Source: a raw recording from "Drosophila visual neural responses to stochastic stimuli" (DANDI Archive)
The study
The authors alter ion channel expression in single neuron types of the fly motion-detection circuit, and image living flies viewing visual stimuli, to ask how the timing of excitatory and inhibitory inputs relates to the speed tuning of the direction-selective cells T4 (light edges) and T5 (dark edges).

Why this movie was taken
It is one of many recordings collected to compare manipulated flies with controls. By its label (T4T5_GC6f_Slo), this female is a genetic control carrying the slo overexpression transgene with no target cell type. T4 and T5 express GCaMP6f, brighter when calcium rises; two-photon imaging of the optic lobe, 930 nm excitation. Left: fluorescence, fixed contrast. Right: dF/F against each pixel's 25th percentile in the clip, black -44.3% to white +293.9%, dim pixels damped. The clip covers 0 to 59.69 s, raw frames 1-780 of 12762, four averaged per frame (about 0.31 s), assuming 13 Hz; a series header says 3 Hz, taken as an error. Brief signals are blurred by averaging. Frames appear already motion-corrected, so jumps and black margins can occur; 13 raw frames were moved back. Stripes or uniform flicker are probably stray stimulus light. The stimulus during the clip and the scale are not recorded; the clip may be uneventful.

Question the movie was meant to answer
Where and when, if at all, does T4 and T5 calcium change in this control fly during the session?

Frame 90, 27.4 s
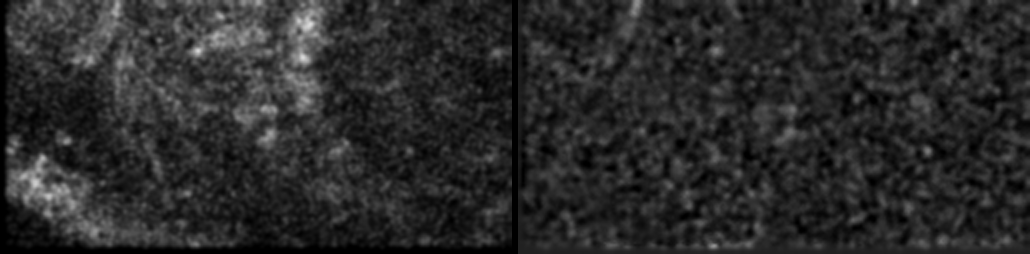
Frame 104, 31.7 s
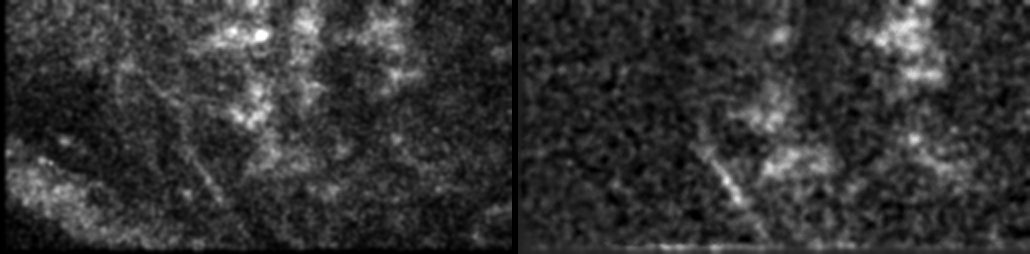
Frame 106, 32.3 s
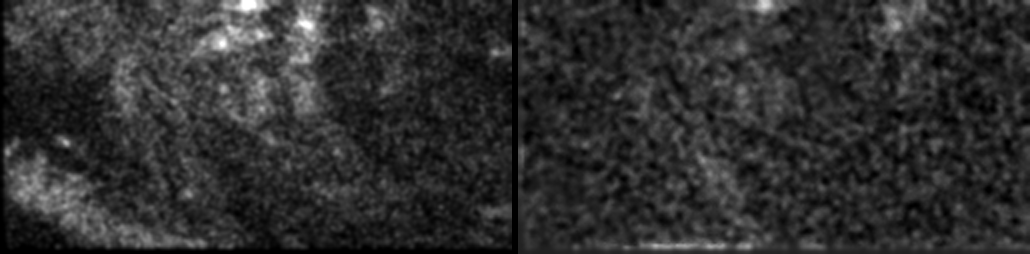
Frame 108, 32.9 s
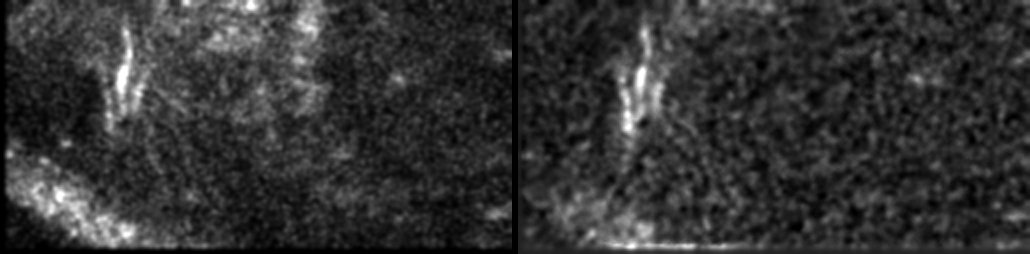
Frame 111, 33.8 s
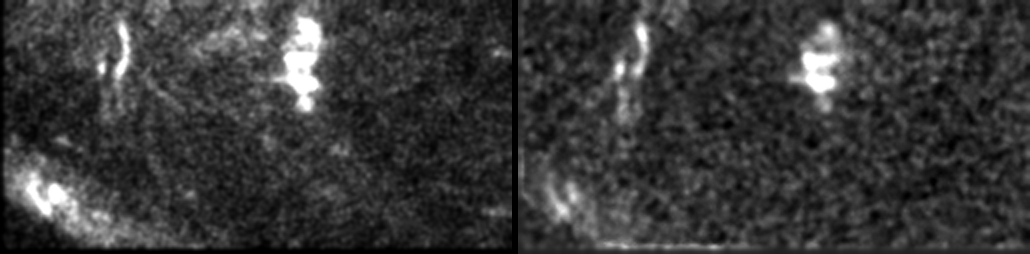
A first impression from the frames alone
The strip carries sweeps opposite to those in flanking neuropil, and both flanks share one direction. Signals run toward the upper limit beside the strip at 23.4-24.9 s, and on both sides of it at 31.4-32.3 and 55.7-56.6 s, while the strip stays flat. Signals run the other way through the strip at 33.5-35.4 and 45.8-47.4 s. Opposed preferred directions in adjacent lobula plate layers are established. Two same-direction regions enclosing an opposite one do not follow simply from four layers with four different cardinal directions. One flank may be dendritic neuropil, the plane may cut layers obliquely, or a diagonal edge may drive two layers.

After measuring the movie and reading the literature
Opposite calcium sweeps in neighbouring fly motion bands
In one fly seeing an unrecorded visual stimulus, a strip of motion-sensing neurons lit up in waves one way in two of two events, and its left neighbour mainly the other way in three of three others; the right side carried waves both ways, so it is not a matching partner of the left.

What cannot be tested comes first: the stimulus log, the raw 13 Hz frames and any anatomical registration are missing, so preferred direction, contrast polarity and layer names are inferred throughout.

T4 and T5 terminals fill four lobula plate layers, one per direction (established; PMC5582866). A moving edge should sweep along a matching layer and leave its opposite quiet.

The core of the clip looks like this. The strip sweeps downward in 2 of 2 named events (+66 and +82 px/s). The left band moves upward in 3 of 3 (path-free r -0.60, -0.66, -0.48), though the path fit at 56 s is weak (r -0.35). The strip is nearly silent then. Repeat maps agree (r 0.82 and 0.70). A second control fly, 1 of 5 other movies, shows both directions in neighbouring bands. Timing is shared with four of four usable movies.

The split is not absolute. No pixel is shared when both repeats are required, but 700 are shared if any upward and any downward event count. The left band's lower end also carries a downward signal at 34 s, separate from the strip's.

The stronger claim, that both flanks share one direction, does not hold. The right side sweeps upward at 31 and 56 s, but it also shows weak downward order in 2 of 2 strip events. At 24 s its 752 core pixels are silent, yet two other right-hand patches fire in upward order; the same patches fire in reverse order at 46 s, sharing 100 of 117 pixels. That is what intermingled dendrites would give, though the core pixels fit this less well. An oblique cut through layers is the main rival, and a diagonal edge recruiting two layers is compatible with either (PMC5047565).

Could processing have made it? Four-frame averaging and smoothing blur speeds and can widen patches, so speeds are rough and some shared pixels may be blur. One optical plane can merge layers, and the first minute gives two repeats at most. None of these reverses a sweep, and image shifts were small in these frames. They could, however, create the appearance of an enclosed strip.

The nearest opened paper is PMC8769539: adjacent oppositely tuned T4/T5 layers, with visible layers depending on depth. Nothing established here is new; the mixed right-hand region is merely unresolved. The source paper's text could not be opened, and its abstract does not mention the pattern. The useful next step is per-pixel tuning from the full session with its stimulus log.

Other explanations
1. Dendritic neuropil on the right (T4 in medulla, T5 in lobula). For: the same patches fire in both orders at 24 and 46 s. Against: its main upward pixels (752 core px) barely respond in strip events (median z 1.5 and 0.9). About 40%.
2. Oblique plane cutting several layers on the right. For: different patches prefer different events. Against: shared pixels at 24 and 46 s; no visible layer borders. About 30%.
3. Right side is a separate region with the left band's direction (first reader's strong form). For: 31 and 56 s events. Against: downward order in 2 of 2 strip events, shared pixels, core silent at 24 s. About 7%.
4. A diagonal or orthogonal edge recruiting two layers at 31/56 s. For: in rec_15982856 these windows drive mainly fibres, while 76-87 drives a large neuropil sweep. Not testable without the stimulus. About 25%, compatible with 1 or 2.
5. Map inversion between neuropils. For: the medulla-lobula path does invert. Against: flanks and strip mainly fire in different events; medulla-lobula plate axons keep their order (PMC6797552). About 8%, overlapping 1.
6. Out-of-plane or lateral spill into the flanks. For: the frame-114 patch at (198,71) is near the strip. Against: separate peaks at x 166 and x 220-243. Explains a minority.
7. Motion, scanning or stimulus light: unlikely for the sweeps (small shifts, local, opposite directions).

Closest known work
Nearest: PMC8769539 (opened, passages). Same: GCaMP6f in T4/T5 terminals, moving edges, adjacent layers oppositely tuned, layers seen depend on depth. Differs: known stimulus, terminals only. Left as new: nothing established; only an unresolved mixed region on the right.
PMC5582866 (opened, passages): four layers - front-to-back, back-to-front, up, down. Same: opposed adjacent layers. Differs: local spots.
PMC5047565 (opened, passages): diagonal gratings activate parts of two cardinal regions. Supports rival 4. Differs: gratings, no travelling sweep.
PMC6797552 (opened, passages): second chiasm anatomy, used for rival 5; no activity.
PMC13211874 (opened, passages): assigns responding T4/T5 pixels to layers A-D by position. Same method idea; differs in question.
PMC12488493 (search result only, not opened): eye structure and T4/T5 preferred directions.

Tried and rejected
Registration jumps as the cause (only frames 5-7). Noise on the right (held-out frames near zero). Chance timing across flies. My own first wording that the right side ignores the 24 s stimulus: wrong, weak patches respond. My own 'no shared pixels': true only under the both-repeats rule. Simple spill for the left band's lower end (separate peak). Enclosed pattern in five other movies (not seen). Full text of the source paper. Not run: raw 13 Hz data, full session, stimulus log and registration were not available.

